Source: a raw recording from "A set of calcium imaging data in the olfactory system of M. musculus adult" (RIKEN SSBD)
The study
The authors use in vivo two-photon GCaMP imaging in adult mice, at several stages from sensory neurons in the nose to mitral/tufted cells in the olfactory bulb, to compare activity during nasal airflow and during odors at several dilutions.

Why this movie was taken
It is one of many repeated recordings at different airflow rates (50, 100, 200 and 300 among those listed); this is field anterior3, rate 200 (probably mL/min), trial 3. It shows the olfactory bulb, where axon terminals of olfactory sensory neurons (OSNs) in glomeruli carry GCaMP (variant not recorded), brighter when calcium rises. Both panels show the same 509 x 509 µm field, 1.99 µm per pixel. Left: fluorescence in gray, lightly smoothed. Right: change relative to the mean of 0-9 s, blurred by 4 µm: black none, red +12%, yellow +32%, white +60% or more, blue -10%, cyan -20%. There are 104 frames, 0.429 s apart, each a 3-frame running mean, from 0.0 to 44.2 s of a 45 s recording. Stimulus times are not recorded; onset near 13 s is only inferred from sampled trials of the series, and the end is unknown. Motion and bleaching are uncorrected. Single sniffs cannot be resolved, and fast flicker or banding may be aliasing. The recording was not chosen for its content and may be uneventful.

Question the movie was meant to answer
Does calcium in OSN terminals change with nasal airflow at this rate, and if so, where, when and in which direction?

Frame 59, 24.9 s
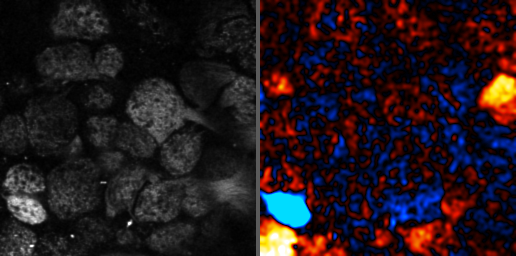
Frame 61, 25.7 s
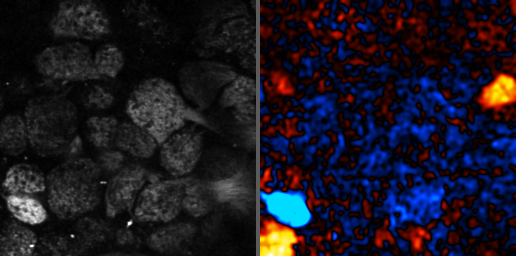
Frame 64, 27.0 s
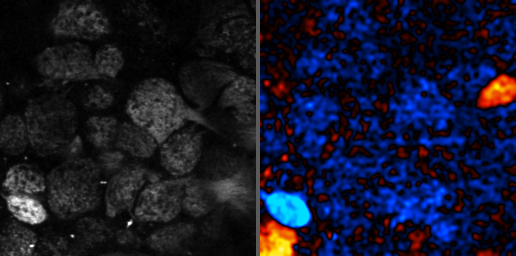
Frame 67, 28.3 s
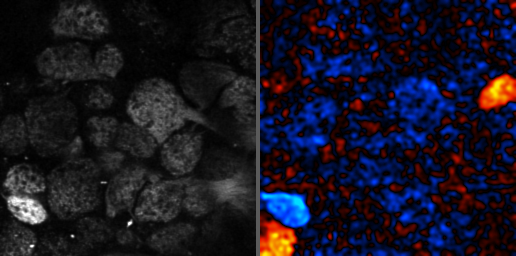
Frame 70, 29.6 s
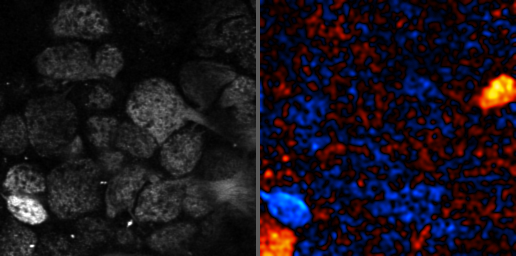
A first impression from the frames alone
One right-edge territory stays active for about 20 s after the shared offset and partly rebounds. Seen: both parts are raised together until about 24 s. The lower part is near baseline by 25.7 s. The upper part holds 20-30%, rises again from about 20% at 27.0 s to 25-29% at 29.6 s, then declines to about 10% at 44.2 s. Inference: passive calcium clearance cannot produce a rise, so renewed or continuing spikes are likely. The border suggests two adjoining receptor channels that look like one during drive. Retained odorant or persistent receptor signalling could sustain the upper one. The summary says the tail recurs in other trials, which makes random drift less likely.

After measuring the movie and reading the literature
One glomerulus stays active after airflow stops
In all six recordings of one patch of mouse olfactory bulb, the smell-nerve endings in one glomerulus stayed bright for about 20 seconds after the other responding endings had mostly gone quiet, while a small second brightening was clear in only three.

What drives this signal is untested: there is no stimulus or breathing trace, no clean-air or no-flow control, no receptor tag and no spike recording. What is seen is a difference in time course between two neighbours.

Most glomeruli follow the airflow, rising near 13 s and dropping soon after about 24 s. At the right edge the upper of two adjoining territories does not. In the main movie both are near 65-70% during flow; by 27 s the lower is at -4% and the upper at 35%, still 15% at 43 s. The border is about 4 um wide. The tail occurs in 6 of 6 movies, at rates 50 to 300, and in each exceeds all 44 control blocks. Registration does not remove it and texture shows no focus change in the main movie. The running mean spans only about 1.3 s and cannot make it.

The rebound is weaker than first reported. The upper territory rises 12 points from 27 to 29.8 s, but the median control block rises 4, because the field is recovering from an undershoot. The rise exceeds every control block in 3 of 6 movies (200_3, 300_1 narrowly, 100_1), and not in 200_4, 200_2 or 50_4. Leaving out the discovery movie, significance depends on the reference: p=0.036 against the lower territory, 0.067 against the blocks, 0.131 against the central glomerulus. Renewed firing is therefore not established.

Two other measurements narrow the first reading. A bottom-left glomerulus also has a tail, in 6 of 6, but it decays smoothly with a time constant of 5-7 s. And the two territories do differ during drive in some movies: the upper is higher at 100 and 50 (21 vs 8%, 17 vs 1%), the lower is higher at 300, and they match in 200_3 and 200_4. A slow component already running during flow would fit the low rates; at the higher rates it cannot be seen.

The best account is two glomeruli, probably of different receptor type, one with lasting input from the nose: persistent receptor signalling or a retained trace odorant. Breathing changed by the flow, slow clearance peculiar to these terminals, and presynaptic disinhibition remain open. Slow clearance is the weaker rival where a rise is clear, but is not excluded in the other 3 movies.

The probable source paper (Iwata 2017) could not be read. The nearest paper opened, PMC6768483, shows mouse sensory terminals responding after odor removal because of a pressure change; flies show post-odor activity in receptor axons (PMC5960692). What may be new is the roughly 20 s airflow tail in one glomerulus beside one without it, in one field of presumably one animal. Clean humidified air with a breathing trace would be the first test.

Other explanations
1. Altered breathing, or continuing sensitivity to it, after flow. For: other glomeruli undershoot near 26-28 s and recover by 30 s, when the rebound occurs. Against: breathing before the flow gave no raised level, so sensitisation is needed for the tail. About 20%; likely contributor to the rebound.
2. Slow terminal calcium clearance specific to this population. For: in 3 of 6 movies no rise stands out, so slow decay remains allowed there. Against: fast partial fall, and a rise in the other 3. About 10%.
3. Presynaptic disinhibition in the bulb after offset. For: timing. Against: difference precedes the offset in 100_1 and 50_4. Untested; about 10%.
4. Motion, focus, bleaching, field drift. Rejected as the cause of the tail. A shared undershoot supplies about a third of the raw rise in the main movie (median block 4.2 of 12.1 points).
Retained odorant versus mechanical persistence: both within the main explanation, not separable.

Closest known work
Nearest opened: PMC6768483 (passages): OSN calcium in mouse bulb; some ventral lateral glomeruli respond after odor removal, traced with clean air to vacuum onset, unlike dorsal ones. Same: glomerulus-specific OSN activity after a nominal stimulus. Differs: response to a new pressure event. Left as possibly new: a tail of about 20 s after airflow in one glomerulus beside one without it.
PMC13116878 (passages): stable glomerulus-specific basal activity partly driven by airflow; cites Iwata 2017 for airflow responses in about half of OSN glomeruli. Differs: steady state, no afterresponse.
PMC5960692 (passages; abstract): odor-specific post-stimulus responses in Drosophila receptor-neuron axons. Differs: insect, odor.
PMC6597857 and PMC9352350 (passages): mouse OSN dynamics and odor maps; no such tail in passages read.
Recalled, not opened: Connelly 2015, Patterson 2013, Carey 2009.

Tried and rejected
Rejected for the tail: focus change, lateral motion, whole-field drift. Could display have made it? Single plane, no projection. The 3-frame running mean (about 1.3 s) blurs timing but cannot create a 20 s tail; it correlates neighbouring frames, so short-window steps have fewer independent samples. Excerpting is not the cause: all 104 frames were used. The 0-9 s baseline sets the zero, and F0 of the two territories is equal. The unknown detector offset affects percentages, not the difference between equally bright territories. The field edge cuts the upper glomerulus; an eroded mask ending before x 252 gave the same result.
Rejected or narrowed claims: only one territory has a tail (the corner has one too); the two parts always look like one during drive (not at 50, 100 or 300); a rebound that repeats generally (3 of 6). Rate dependence of the tail is a trend only: one movie each at 50, 100 and 300, and the three 200 movies span 27-45%. 300_2 not opened (limit of 5). Search for long-lasting OSN responses gave no closer match; the last query was refused, searches used up.

